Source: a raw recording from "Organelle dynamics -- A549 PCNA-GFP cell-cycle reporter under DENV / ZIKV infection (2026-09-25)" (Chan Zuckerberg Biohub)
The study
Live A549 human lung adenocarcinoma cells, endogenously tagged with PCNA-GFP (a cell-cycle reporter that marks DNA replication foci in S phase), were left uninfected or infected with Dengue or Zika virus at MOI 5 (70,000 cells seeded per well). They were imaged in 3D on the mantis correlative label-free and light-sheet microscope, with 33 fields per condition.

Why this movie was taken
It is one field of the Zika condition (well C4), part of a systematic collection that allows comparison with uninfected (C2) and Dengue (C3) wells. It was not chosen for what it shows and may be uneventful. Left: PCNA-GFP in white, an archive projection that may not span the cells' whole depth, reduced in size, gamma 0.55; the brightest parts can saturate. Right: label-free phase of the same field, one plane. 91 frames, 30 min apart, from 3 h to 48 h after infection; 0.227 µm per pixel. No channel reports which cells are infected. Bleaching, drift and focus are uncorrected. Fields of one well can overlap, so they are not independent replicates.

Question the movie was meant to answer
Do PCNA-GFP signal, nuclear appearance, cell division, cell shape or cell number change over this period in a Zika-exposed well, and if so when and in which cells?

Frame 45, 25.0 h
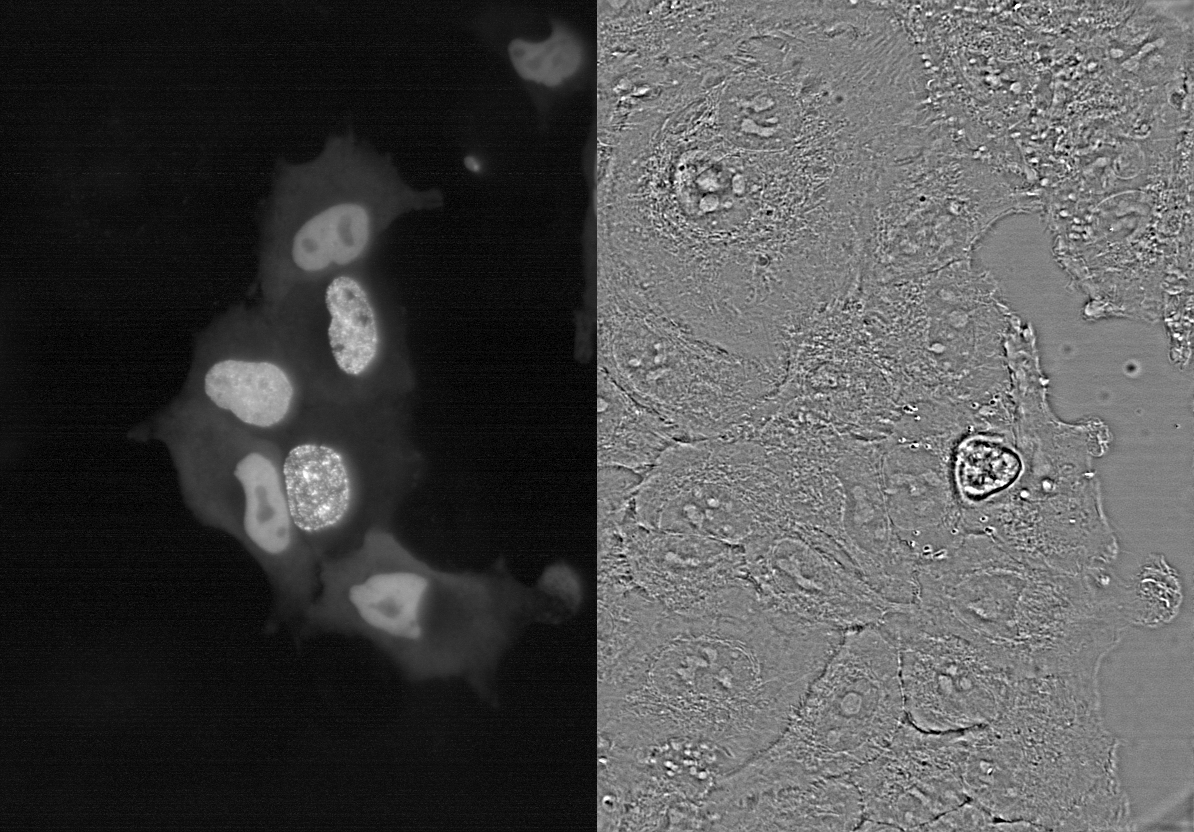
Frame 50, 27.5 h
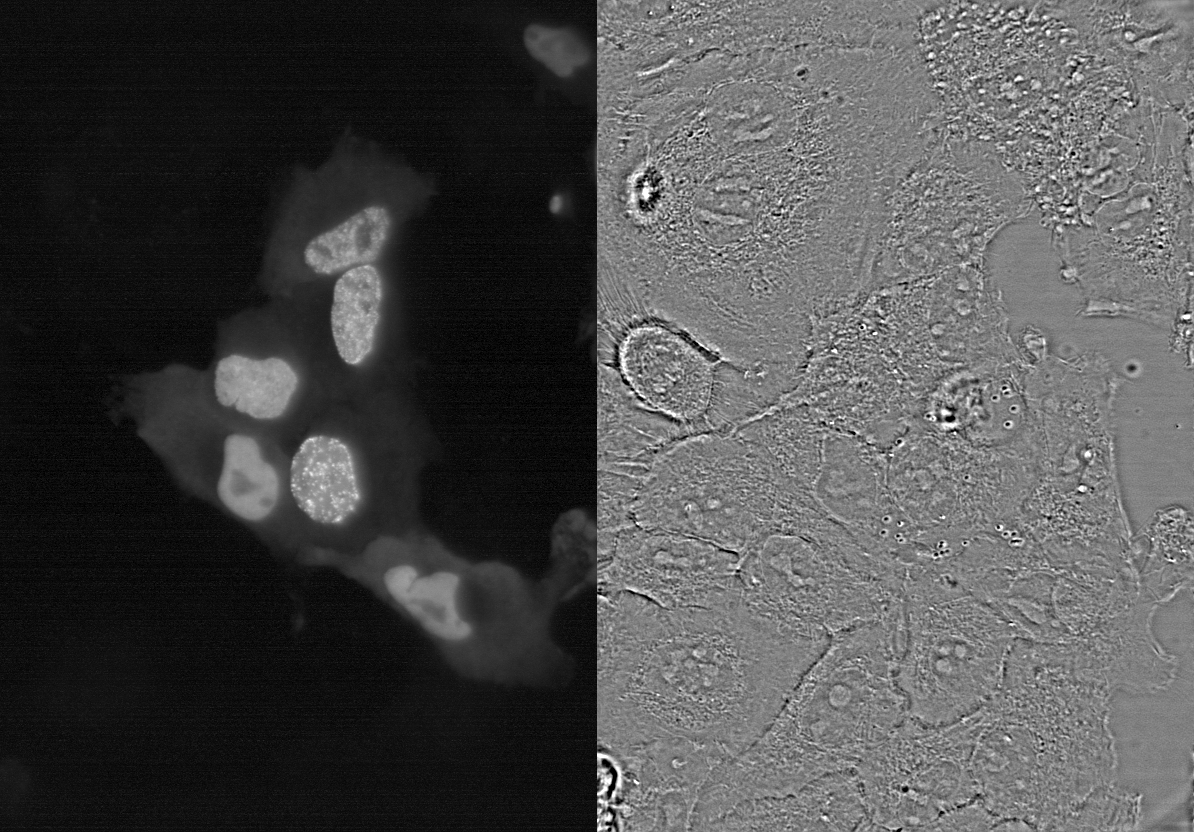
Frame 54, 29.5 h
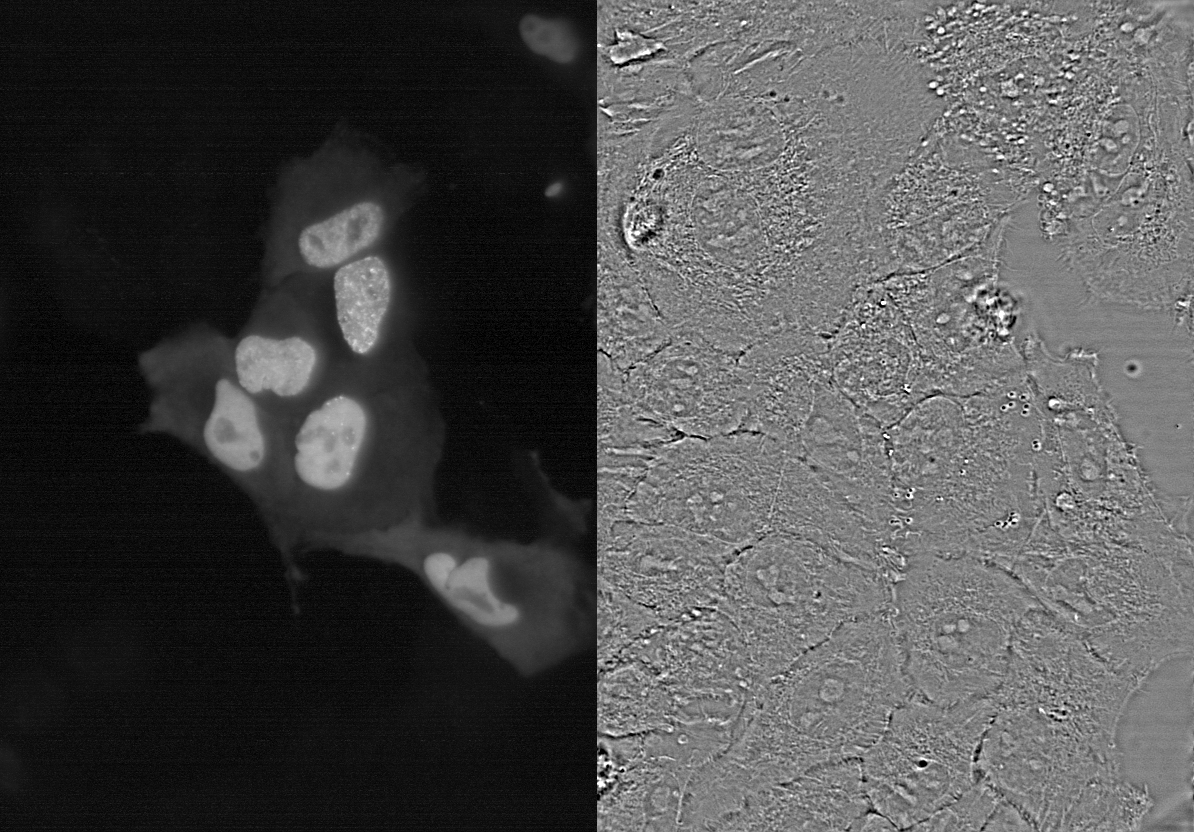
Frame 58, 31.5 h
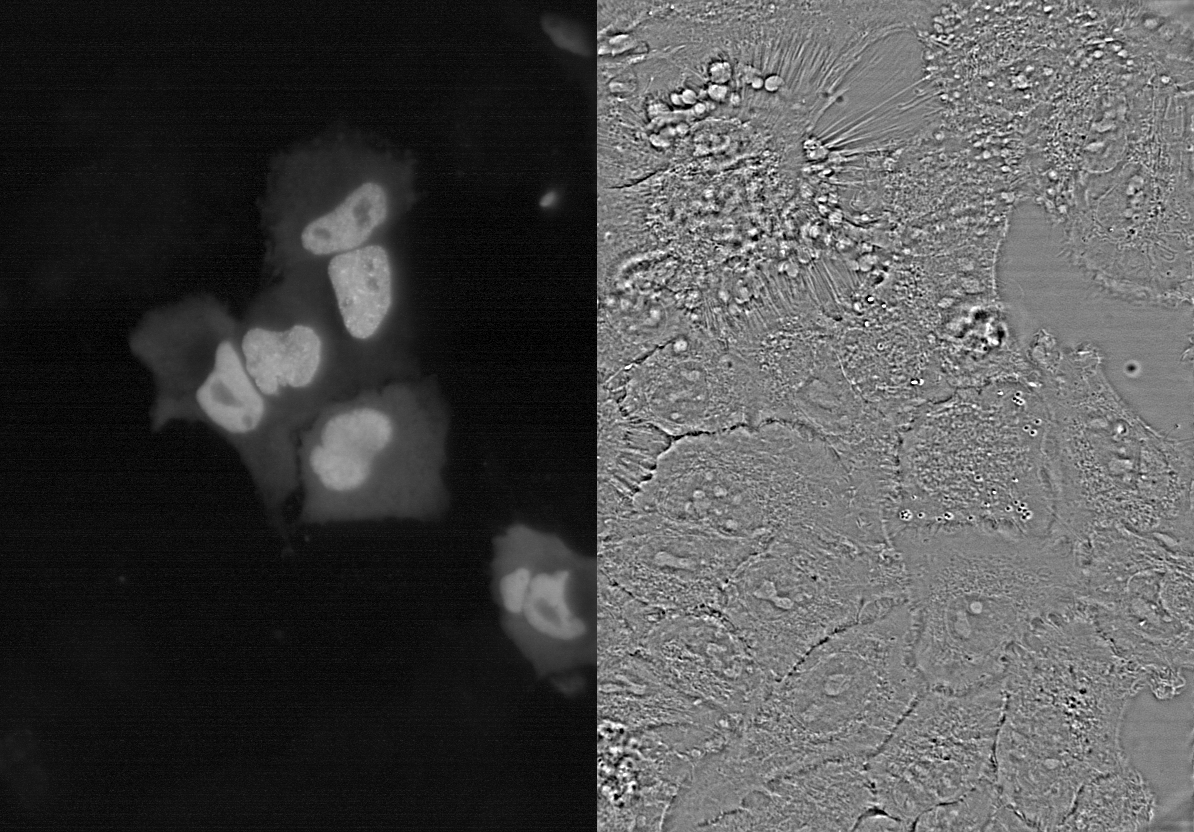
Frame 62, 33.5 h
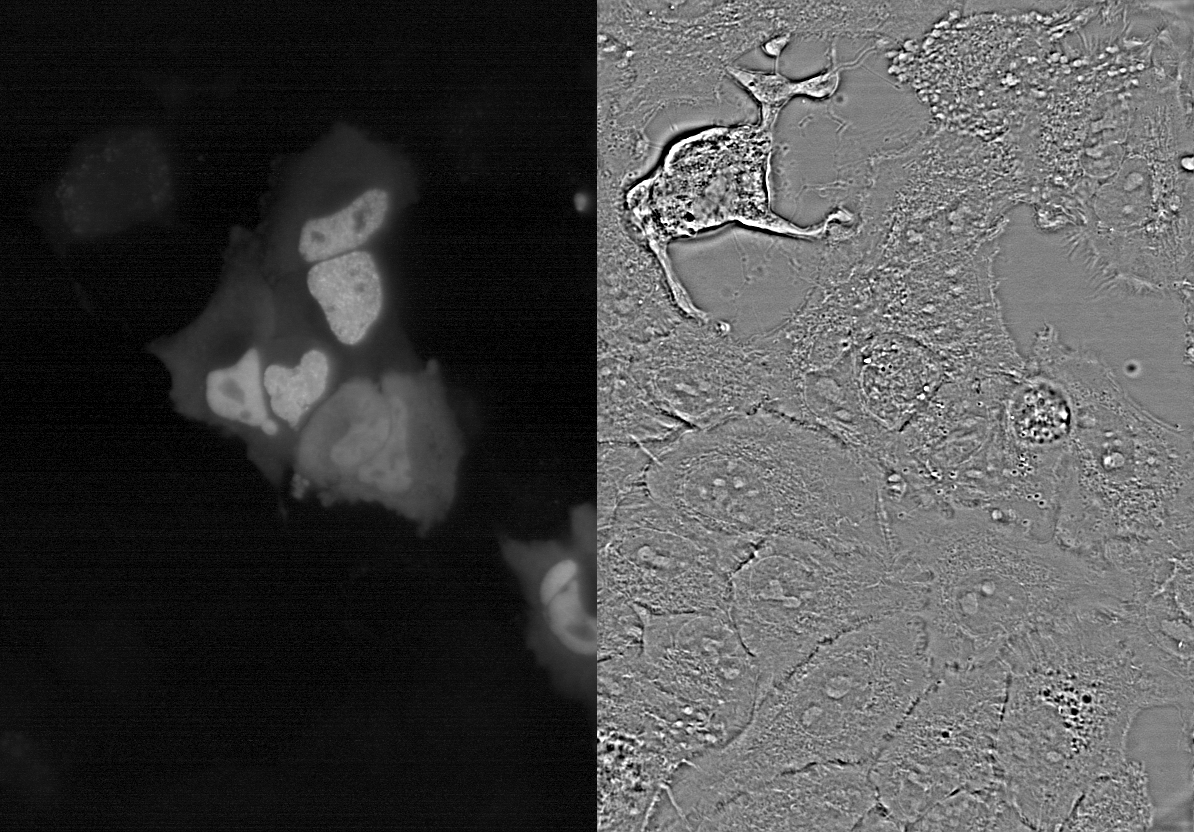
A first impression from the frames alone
Abrupt loss of S-phase PCNA foci with no late-S pattern, then about 25 h undivided. Seen: bright fine foci at 22 h are replaced by a nearly smooth, faintly mottled nucleus by 22.5-23.5 h, about 9.5 h after S entry. No coarse late-S stage appears, and the cell does not divide by 48 h. Its sister, in the same cluster and under the same light, coarsens, clears and divides at 32 h. The mother generation coarsened, cleared and divided within about 1-2 h. Established: late heterochromatin replication normally gives coarse foci before clamps unload. Inference: premature clamp unloading or a stall before late S or in G2, from replication stress, DNA damage, light dose or infection. Infection cannot be assigned.

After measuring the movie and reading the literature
Zika-well cells lose replication dots before late S
In two Zika-exposed fields, 4 of 7 tracked cells that began copying their DNA 12.5 hours or more after exposure lost their copying dots without the usual final pattern (one abruptly, three gradually), 2 more died before reaching it and 1 completed it, whereas all 10 comparable uninfected cells reached it; whether the affected cells were infected is unknown.

What could not be tested comes first. No channel shows infection, DNA content or DNA synthesis; Dengue and a second well were not examined; scoring was unblinded. Cause and mechanism are therefore untested.

A cell copying its DNA shows PCNA as dots. In these A549 cells, bright patches at S entry give way to fine dots, then coarse bright spots for hours, then a smooth nucleus and mitosis. The first reader noticed one daughter that skipped the end of this sequence, and the pixels confirm it.

Its foci appear at 13.0 h, are sharp at 22.0 h and gone at 22.5 h. Texture halves in one step (0.108 to 0.052), while the touching sister's rises slightly and the cell's brightness and edge width do not jump. The sister coarsened over about 5 h and divided. This cell never coarsened, kept a faint mottle, became lobed and had not divided by 48 h.

Missing late S is not unique to it. Both daughters of the upper mother entered S at 20 and 26 h and faded gradually without coarsening or dividing; so did one cell in a second Zika field, which later died. Of 7 tracked Zika-well cells entering S at or after 12.5 h, 4 faded, 2 died uncoarsened and 1 coarsened; of 10 uninfected cells, 10 coarsened (p=0.0006, or 0.004 without deaths). That cut was chosen afterwards and relatives are counted separately, so p is only descriptive. All 7 Zika-well cells already in S by about 12 h coarsened.

Against this reading: the sister finished S in the same window; the abrupt fall resembles the weakest normal S exit (0.48 vs 0.46); two fading cells keep texture above their own pre-S level; and one dying Zika cell rose x1.45, near the weakest control (x1.52).

Could the projection have made this? For the abrupt cell, very unlikely. For the gradual ones focus was not checked throughout, and reduced image size may hide faint foci.

Infection stress is the favoured but inferred cause. The nearest paper opened, PMC8265652, shows eIF2alpha phosphorylation and falling host translation in Zika-infected A549 over these hours; such stress slows forks (PMC7366693). PMC10653888 saw no translation arrest with Zika, and histone shortage might retain rather than release PCNA. DNA-damage signalling, and a G2 arrest after an unseen late S, remain open.

The record has no paper. What is left as new is the live single-cell view of foci fading before late S. I did not find that in print, but could not open Hammack 2019.

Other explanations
1. Replication stress or DNA damage not specific to Zika, such as light dose: about 20%. For: no damage marker exists. Against: uninfected cells filmed with the same timing finished S at 42-48 h, and B finished beside A. Equal light dose is assumed, not recorded.

2. True S completion with a short or invisible late stage, then long G2 arrest (for A): about 10%. For: G2-like area (219 vs 229 µm²); fall of 0.48 like the weakest normal exit (0.46; most complete normal exits 0.14-0.37). Against: no coarsening at 30-min sampling, S shorter than 12 of 12 fully seen controls, residual mottle. DNA content unknown.

3. Projection or focus artefact: about 3% for A, where sister, mean and edge width are unchanged. Higher for the gradual cells: edge width was checked only for frames 34-46, not through the later fading of C and D, and not at all for Z2c.

4. A slow or abnormal sublineage: about 5%. Against: A's mother and sister cycled, and Z2c lies in another movie; overlap of fields was not excluded.

5. The neighbour that bleb-collapses at 23.5 h: about 2%; it comes 1 h after A's loss.

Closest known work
Nearest opened: PMC8265652 (passages). Zika in A549; eIF2alpha phosphorylation and host translation loss at 16-48 h. Same cell line and time window; bulk lysates, and the passages read do not address DNA replication. Left as new: single living cells whose PCNA foci fade before late S.
PMC7366693 (opened, passages): the integrated stress response slows forks within 1 h through histone shortage, in U2OS. No flavivirus and no live PCNA in the passages read.
PMC10653888 (opened, passages): eIF2alpha phosphorylation peaks at 24 h in Zika-infected A549, but no translation arrest. Supports the timing, contradicts the route.
PMC9093132 (opened, passages): Zika, DNA damage and unscheduled mitosis in neural progenitors; mitotic entry, not mid-S loss of foci.
Hammack et al. 2019 (J Virol 93; reference in PMC9093132; could not be opened): by title, a Zika DNA damage response in neural progenitors. I recall that it reports S-phase arrest, which would be the closest precedent; memory only, unchecked.
PMC9606669 (opened, passages): DNA-PKcs and Zika in A549; no PCNA or cell-cycle passage returned.
PMC5464964 and PMC3447815 (abstracts only): endogenous PCNA reporters and S-phase stages; no infection.

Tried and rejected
Focus or exposure change at frames 39-40 for A: rejected. Saturation and repeated frames: rejected. Coarse stage missed between frames: unlikely, it lasts hours in B and controls. Uniqueness of A: rejected for missing late S (C, D, Z2c), kept for abruptness. Light dose: weakened, not excluded. Area and summed PCNA as DNA-content proxies: not used, because masks merge or split touching nuclei and bleaching is uncorrected. The E_left track jumped cells and was discarded; the first tracker split nuclei and was replaced.

